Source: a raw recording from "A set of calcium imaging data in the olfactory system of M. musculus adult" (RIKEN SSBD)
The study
The authors use in vivo two-photon imaging of GCaMP in sensory neuron cell bodies, their axon terminals in olfactory bulb glomeruli, and mitral/tufted cells, to compare activity during nasal airflow (natural breathing, artificial sniffing or continuous flow) and during odors at several dilutions.

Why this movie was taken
It is one trial of many, not chosen for its content. It shows the olfactory bulb of a living, tracheotomized mouse; the GCaMP3 signal (brighter when calcium rises) is inferred to come from mitral/tufted dendrites in glomeruli. The odor, valeraldehyde 1:100, is inferred from the file label. It lasts 12 s; onset near 55 s (so end near 67 s) is inferred, not recorded. Artificial sniffing, about one cycle per 0.6 s (inferred), is not marked. Both panels show the same 342 x 24 µm strip. Top: fluorescence in gray. Bottom: dF/F against the mean of 48-53 s; black no change, red +30%, yellow +80%, white +150% or more, blue -25%, cyan -50%. Frames are 0.100 s apart, each the mean of 3 scans, covering 48.0-75.9 s of an 81 s recording. The dF/F is blurred by 4 µm; detector offset, motion and bleaching are uncorrected.

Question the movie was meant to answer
Does fluorescence in this strip change around the odor period or with the sniff cycle, and if so where and when?

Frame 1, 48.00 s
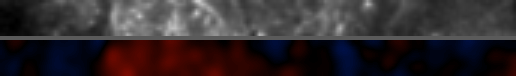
Mitral and tufted cells are the output neurons of the olfactory bulb, and the strip probably crosses their apical dendritic tufts in several glomeruli. In each glomerulus, axons of sensory neurons sharing one odorant receptor release glutamate onto these tufts. Depolarization then lets calcium in through NMDA receptors and voltage-gated channels, and GCaMP3 brightens, while periglomerular and short-axon cells shape the response through inhibition. Other work shows that nasal airflow alone can drive some sensory neurons, which respond to mechanical as well as chemical stimuli. Because the mouse is tracheotomized, nasal flow is set separately from lung breathing. The trial can therefore ask which glomeruli follow artificial sniffs and how valeraldehyde, an aldehyde expected near 55 s, changes that.

The system is now in its pre-odor state, but it is not uniformly quiet. One bright, curved-edged domain about 80 µm across, the size of a glomerulus, holds calcium slightly above its own 48-53 s mean, about 8% on average and up to about 15% in places, and the rise spills a little past one border. The neighbouring neuropil sits near or slightly below baseline. A rise filling a whole glomerulus suggests its tufts are active together, perhaps driven by a sniff or by spontaneous bursting, though slow drift or tissue motion could contribute. One frame cannot separate these; a repeat about every 0.6 s would favour airflow.

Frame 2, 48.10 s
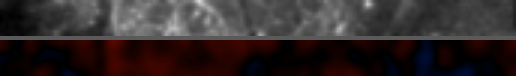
The mitral/tufted tufts in the bright glomerulus probably hold a little less calcium than 0.1 s ago, but they have not returned to baseline. Their dF/F eases from about +8% to about +5%, unevenly, with a patch inside the domain close to zero. Meanwhile the glomerular neuropil on either side, which was slightly below its mean, comes up just above it, so the contrast between this glomerulus and its neighbours shrinks.

If the fall is real, the tufts are probably past the peak of a brief depolarization, with pumps and exchangers clearing calcium. A loss of about three percentage points in 0.1 s is slow enough for GCaMP3, which usually takes a few tenths of a second to dim by half, so the indicator gives no reason to invoke movement. A narrow raised band remains along one glomerular border, where a small change of focus would also show. The opposite change in the neighbours is only a few percent in one step and does not show that inhibition has lifted. One falling step cannot yet establish a sniff cycle.

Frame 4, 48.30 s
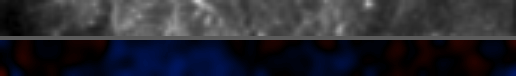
The tufts in the bright glomerulus continue to lose calcium signal. Their dF/F passes from about +5% through baseline at 48.2 s to about -5% now, across almost the whole domain and with a sharp edge at one border. The fine dendritic structures dim while keeping their positions, and most neighbouring neuropil stays near baseline. This steady, glomerulus-bounded fall of about 5 points per 0.1 s makes a real calcium decline likely, although a change of focus is not excluded.

Probably the shared sensory input has paused, the tufts have repolarized, and pumps and exchangers are clearing calcium. A value below zero need not mean inhibition below rest: the 48-53 s mean would include any earlier peaks, so a trough falls under it. The fall has lasted about 0.3 s, half the inferred sniff period, which fits a sniff's falling phase, but a rebound by about 48.6 s is needed to support it. The dimmer glomerulus across the dark gap brightens to about +5% at 48.2 s and falls back to baseline. That is several times the flicker of the far neuropil, so it may be a small beat of its own, about 0.2 s after its neighbour's high point.

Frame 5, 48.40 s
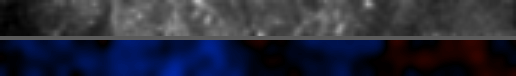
The tufts in the bright glomerulus are still losing calcium signal, with dF/F moving from about -5% to roughly -9%. The dimming is also no longer confined to them: the dimmer glomerulus on one flank and a second, glomerulus-sized domain beyond a near-baseline gap now sit about 5% below their means. The far neuropil stays slightly above its mean instead, by about 2%.

A shared pause in sensory drive could let tufts in several glomeruli repolarize and clear calcium together, with smaller swings where airflow drives their receptor neurons weakly. The far neuropil might have little airflow input, but a few percent in one frame is too little to claim a different phase. This broader dimming weakens my argument at 48.30 s from a sharp glomerular boundary, because a slight focus shift in tilted tissue could lower several regions and raise another. The fall has lasted about 0.4 s, which still fits a fast-rise, slow-decay sniff response, but no rebound has begun.

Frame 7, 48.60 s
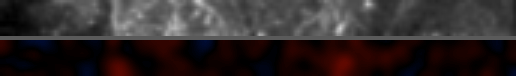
The tufts in the bright glomerulus have stopped losing calcium signal and probably begun a new rise. Their dF/F holds near -8% at 48.5 s, then reaches baseline or just above it within one 0.1 s step. The second domain recovers earlier, nearing baseline by 48.5 s and then rising to about +6%. A slow fall followed by a fast rise fits renewed glutamate release onto the tufts, with calcium entering faster than it is cleared, and the timing meets the rebound by 48.6 s that I asked for in support of a sniff.

This is not yet a sniff cycle: the starting level of about +8% has not returned. The dimmer glomerulus beside the bright one also dips to about -8% and recovers in the same step, fine dendrites look sharper, and the strongest increases lie at a glomerular edge and a bright spot, where tissue movement would show most. Lung breathing or heartbeat could supply such movement, so airflow remains a guess.

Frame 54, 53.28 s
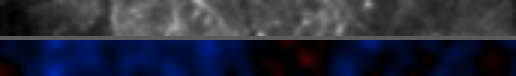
The tufts keep cycling before the expected odor, with eight rises in the bright glomerulus since 48.6 s, about 0.6 s apart. The dimmer glomerulus across the dark gap follows the same beat with similar or slightly larger swings, about -10% to +10%, and the second domain follows more weakly and less regularly, about -5% to +5%. In the latest cycle the dimmer glomerulus rises first, to about +14% at 52.9 s. The bright one climbs from -6% to +5% and the second domain peaks last, near +6% at 53.0 s; all then fall. Over the eight beats, however, no glomerulus leads consistently: on average they peak within a few hundredths of a second of each other. The far neuropil varies by only about 1%.

So regular a beat, confined to glomerular domains, now favours sniff-timed glutamate release. The dendrites shift sideways by only about 0.1 µm, and that jitter repeats faster, about every 0.36-0.38 s, a plausible lung-breathing rate, so breathing movement explains the 0.6 s rhythm poorly. Changes in depth are not excluded.

One small dendritic patch at the border of the second domain has crept up to about +9% since 51.6 s with little rhythm, suggesting sustained calcium or slow focus drift. The general troughs resemble those near 48.4 s, so no overall change in baseline is evident.

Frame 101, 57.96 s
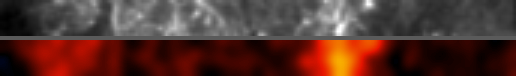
Mitral/tufted tufts in two glomeruli have abruptly taken up a large, sustained calcium load, probably because valeraldehyde excites the receptor neurons feeding them. At 54.98 s the second domain was about 10% below its mean; it then rises within a few frames, with the dimmer glomerulus starting in the same 0.1 s step at about 55.1 s and the bright one about 0.1 s later. By 55.3-55.4 s the second domain's core averages about +65% and the dimmer glomerulus +50%, against +15% in the bright one. The second beat, near 55.9 s, is stronger: about +80% in the core, over +90% at its brightest part, and +28% in the bright glomerulus. Dendrites keep their positions while brightening, so focus drift cannot explain this. No odor marker is present, so attribution to valeraldehyde remains an inference.

In the latest cycle the brightest part of the core still swings between about +60% and +85%, and the dimmer glomerulus between about +18% and +40%, rising about 0.1 s before the others. The bright glomerulus falls close to baseline and peaks near +20%. Odor response therefore does not follow the size of the earlier rhythm: the second domain had cycled least and now responds most. Probably each sniff renews glutamate release before calcium clears and slow GCaMP3 dims, keeping troughs high; persistent depolarization could contribute.

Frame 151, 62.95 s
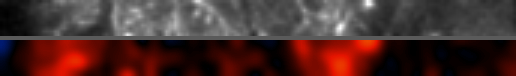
The tufts in the second domain are still driven by the odor, probably, but their response has weakened, and the sniff-locked swing now makes up more of what is left. Their core now swings from about +50% to about +15-20%, against roughly +80% to +50% near 57.5-58 s. The swing itself has shrunk only modestly, while the level beneath it has fallen by almost half. The dimmer glomerulus has faded in similar proportion, to about +10-30%, and the bright one still returns to about its mean between beats.

If the odor is still on, receptor-neuron adaptation, presynaptic inhibition of their terminals or feedback onto the tufts could be cutting glutamate drive. Falling odor delivery is another explanation. Bleaching or drift could lower all troughs, but hardly explains so large a loss in two glomeruli while the far neuropil stays a few percent above its mean.

The core now falls by more than half in 0.4 s, so slow GCaMP3 alone probably did not hold the earlier troughs high; persistent depolarization seems likelier than I suggested. The three glomeruli peak within about 0.1 s of each other, the dimmer one about 0.05 s ahead of the bright one on average. A small bright structure at the second domain's border fades less than its core, suggesting dendrites there differ in input or inhibition, or slight tissue shift.

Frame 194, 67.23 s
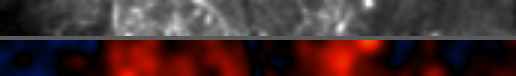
Tufts in the dimmer glomerulus have probably lost their odor drive and have now missed a beat. Over the last seconds their peaks shrank from about +30% to +20%, and the troughs reached baseline by about 66.4 s, so the sustained part of the response had already run down. After a last peak of about +21% at 66.7 s they fall to baseline within 0.3 s and stay there, although this is when the next rise is due. The bright glomerulus rises on schedule from about -3% to +14%, a jump of ordinary size, so the rhythm is still being delivered there.

Odor ending near 67 s could withdraw glutamate drive, while receptor adaptation or lingering inhibition weakens the airflow response. One late or missed beat cannot decide this.

The second domain has not switched off. Its core peaks held near +40-55% from 63 s to 66.2 s, arguing against progressive bleaching, but the last beats are smaller: about +38% at 66.7 s, a trough of +16%, and only about +26% so far in the current rise. Its drive may be failing too, though more slowly than in the dimmer glomerulus. Residual odor or slow glomerular recovery could sustain it.

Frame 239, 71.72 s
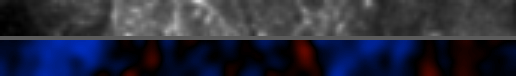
Mitral/tufted tufts in the second domain have lost their odor-driven calcium load, and most of the domain now sits below its pre-odor mean. Its core fell from about +26% at 67.2 s to baseline by 67.7 s and now stays at about -5% to -10%, or -15% at its lowest part. Odor clearance probably removed the glutamate drive, so whatever sustained the core at 67.23 s did not last. The dimmer glomerulus, which missed the beat at 67.2 s, sank to -15% by 67.6 s and to about -20% near 68.8 s.

The sniff-like rhythm continues but is weaker. The dimmer glomerulus resumed beating at 67.9 s without reaching baseline, and now varies between about -17% and -8%; before the odor it peaked at about +10-15%. The bright glomerulus peaked at +18% at 67.3 s and now goes only from about -7% to +4%. Because the reference mean includes earlier peaks, losing those peaks alone pushes dF/F negative, which could account for the second domain. It cannot fully account for the dimmer glomerulus, whose troughs lie below its pre-odor troughs of about -6% to -14%. Adapted receptor neurons, or lingering inhibition of their terminals or of the tufts, could be responsible; in other mice, suppressed mitral/tufted calcium nearly always came with reduced glutamate input [PMC8059884].

Uniform bleaching fits poorly, since far neuropil stays near baseline and one border patch in the second domain remains slightly high. Local focus drift could still deepen the deficit.

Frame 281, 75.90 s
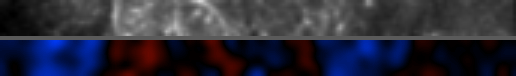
The tufts in the bright glomerulus still follow the sniff-like rhythm, while the two glomeruli that responded most during the odor period have not recovered. The bright glomerulus's beats weakened around 72-73.5 s, when its peaks barely reached its mean, and then returned. In the latest cycle it rises from about -6% to +9% in about 0.3 s and starts to fall again. This is close to its pre-odor range, so its sensory drive probably continues and uniform bleaching remains a poor explanation. The cause of the brief weakening is not visible; a fluctuation in drive or focus could produce it.

The dimmer glomerulus climbs from about -15% to -5%, then falls back. It peaks with or just before its neighbour, so its rhythm is smaller than before odor but again in step, unlike at 67.23 s. The second domain stays near -5% to -9%, with little rhythm.

A deficit that has lasted about 8 s in the dimmer glomerulus is too long for GCaMP3 decay. Receptor-neuron adaptation or lingering inhibition could reduce airflow-driven glutamate release, although local focus drift remains possible. The movie ends before showing whether they recover.

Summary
Mitral/tufted tufts sum glutamate input from receptor neurons in their glomerulus, and GCaMP3 reports the resulting calcium. From 48 to 55 s, the tufts cycled every 0.60 s. The bright and dimmer glomeruli both swung by about ±10% with no consistent lead, and the second domain followed more weakly, at about ±5%.

Calcium jumps at about 55.1 s, in the dimmer glomerulus and second domain together and in the bright one about 0.1 s later. In the second domain's core, beats peak near +80% from 55.9 to 57.8 s (over +90% in its brightest part), then decline with rhythmic dips. Valeraldehyde probably drove this. The dimmer glomerulus responded moderately, up to +50%; the bright one peaked at +28% near 55.9 s and then mainly kept its rhythm. Adaptation or inhibition could explain the decline.

The response ends in steps. The dimmer glomerulus misses its beat at about 67.2 s, and the second domain's core falls from +26% to baseline between 67.2 and 67.7 s. The dimmer glomerulus then stays low, averaging about -12%, and the second domain lies slightly below baseline, while the bright one still cycles at 75.9 s.

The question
The movie largely answers it. A change around the odor period is clear: two glomeruli rise at about 55.1 s and lose the response between 67.0 and 67.7 s, roughly 12 s later; 53.28, 67.23 and 75.90 s give the spatial contrast. Three other trials with the same odor label show similar onsets (55.0-55.4 s) and losses. Without an odor marker or blank trial, valeraldehyde as the cause remains inferred.

The rhythm is also clear, though sniffs are unmarked. It keeps a 0.600 s period through the trial and in the three others, as an external pump would. It is about equally strong before odor in the bright and dimmer glomeruli (48.00 against 48.40 s for the bright one) and modulates the odor response. Sideways tissue jitter is about 0.1 µm, and its main faster component repeats every 0.32-0.37 s across trials, so lung breathing explains the rhythm poorly; changes in depth were not measured. Far neuropil varies by about 1% before odor and rises only about 4% during it.

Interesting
1. Following the rhythm did not predict responding to odor. The bright and dimmer glomeruli cycled equally before odor but averaged about +8% and +22% during it, while the second domain cycled least and responded most. Airflow sensitivity and odor tuning may be separate receptor properties. The contrast is sure here; its cause is not. Vary flow and odor independently while imaging receptor terminals and tufts.

2. As the second domain's response shrank, its cycles became relatively deeper: the core's mean fell from about 65% to 35% between 56-58 s and 64-66.5 s, its swing only from about 31 to 22 points. Steady drive may adapt while each sniff still renews release. Confidence is moderate, since indicator saturation could compress the early swings. Compare continuous flow with sniffing, and block presynaptic GABA-B receptors.

3. After odor, the dimmer glomerulus ran about 12% low with a smaller rhythm while its neighbour kept cycling. The same deficit, 10-14%, appears in all four trials, so chance focus drift is unlikely. The second domain's smaller deficit does not repeat consistently. Receptor adaptation or lingering inhibition could do this; in other mice, glomerular habituation after a 30 s odor was traced to the receptor neurons rather than their synapses [PMC4585128]. Confidence in the dimmer glomerulus's deficit is fairly high, in its cause low. Record longer, with blank trials, a calcium-insensitive marker and receptor-terminal imaging.

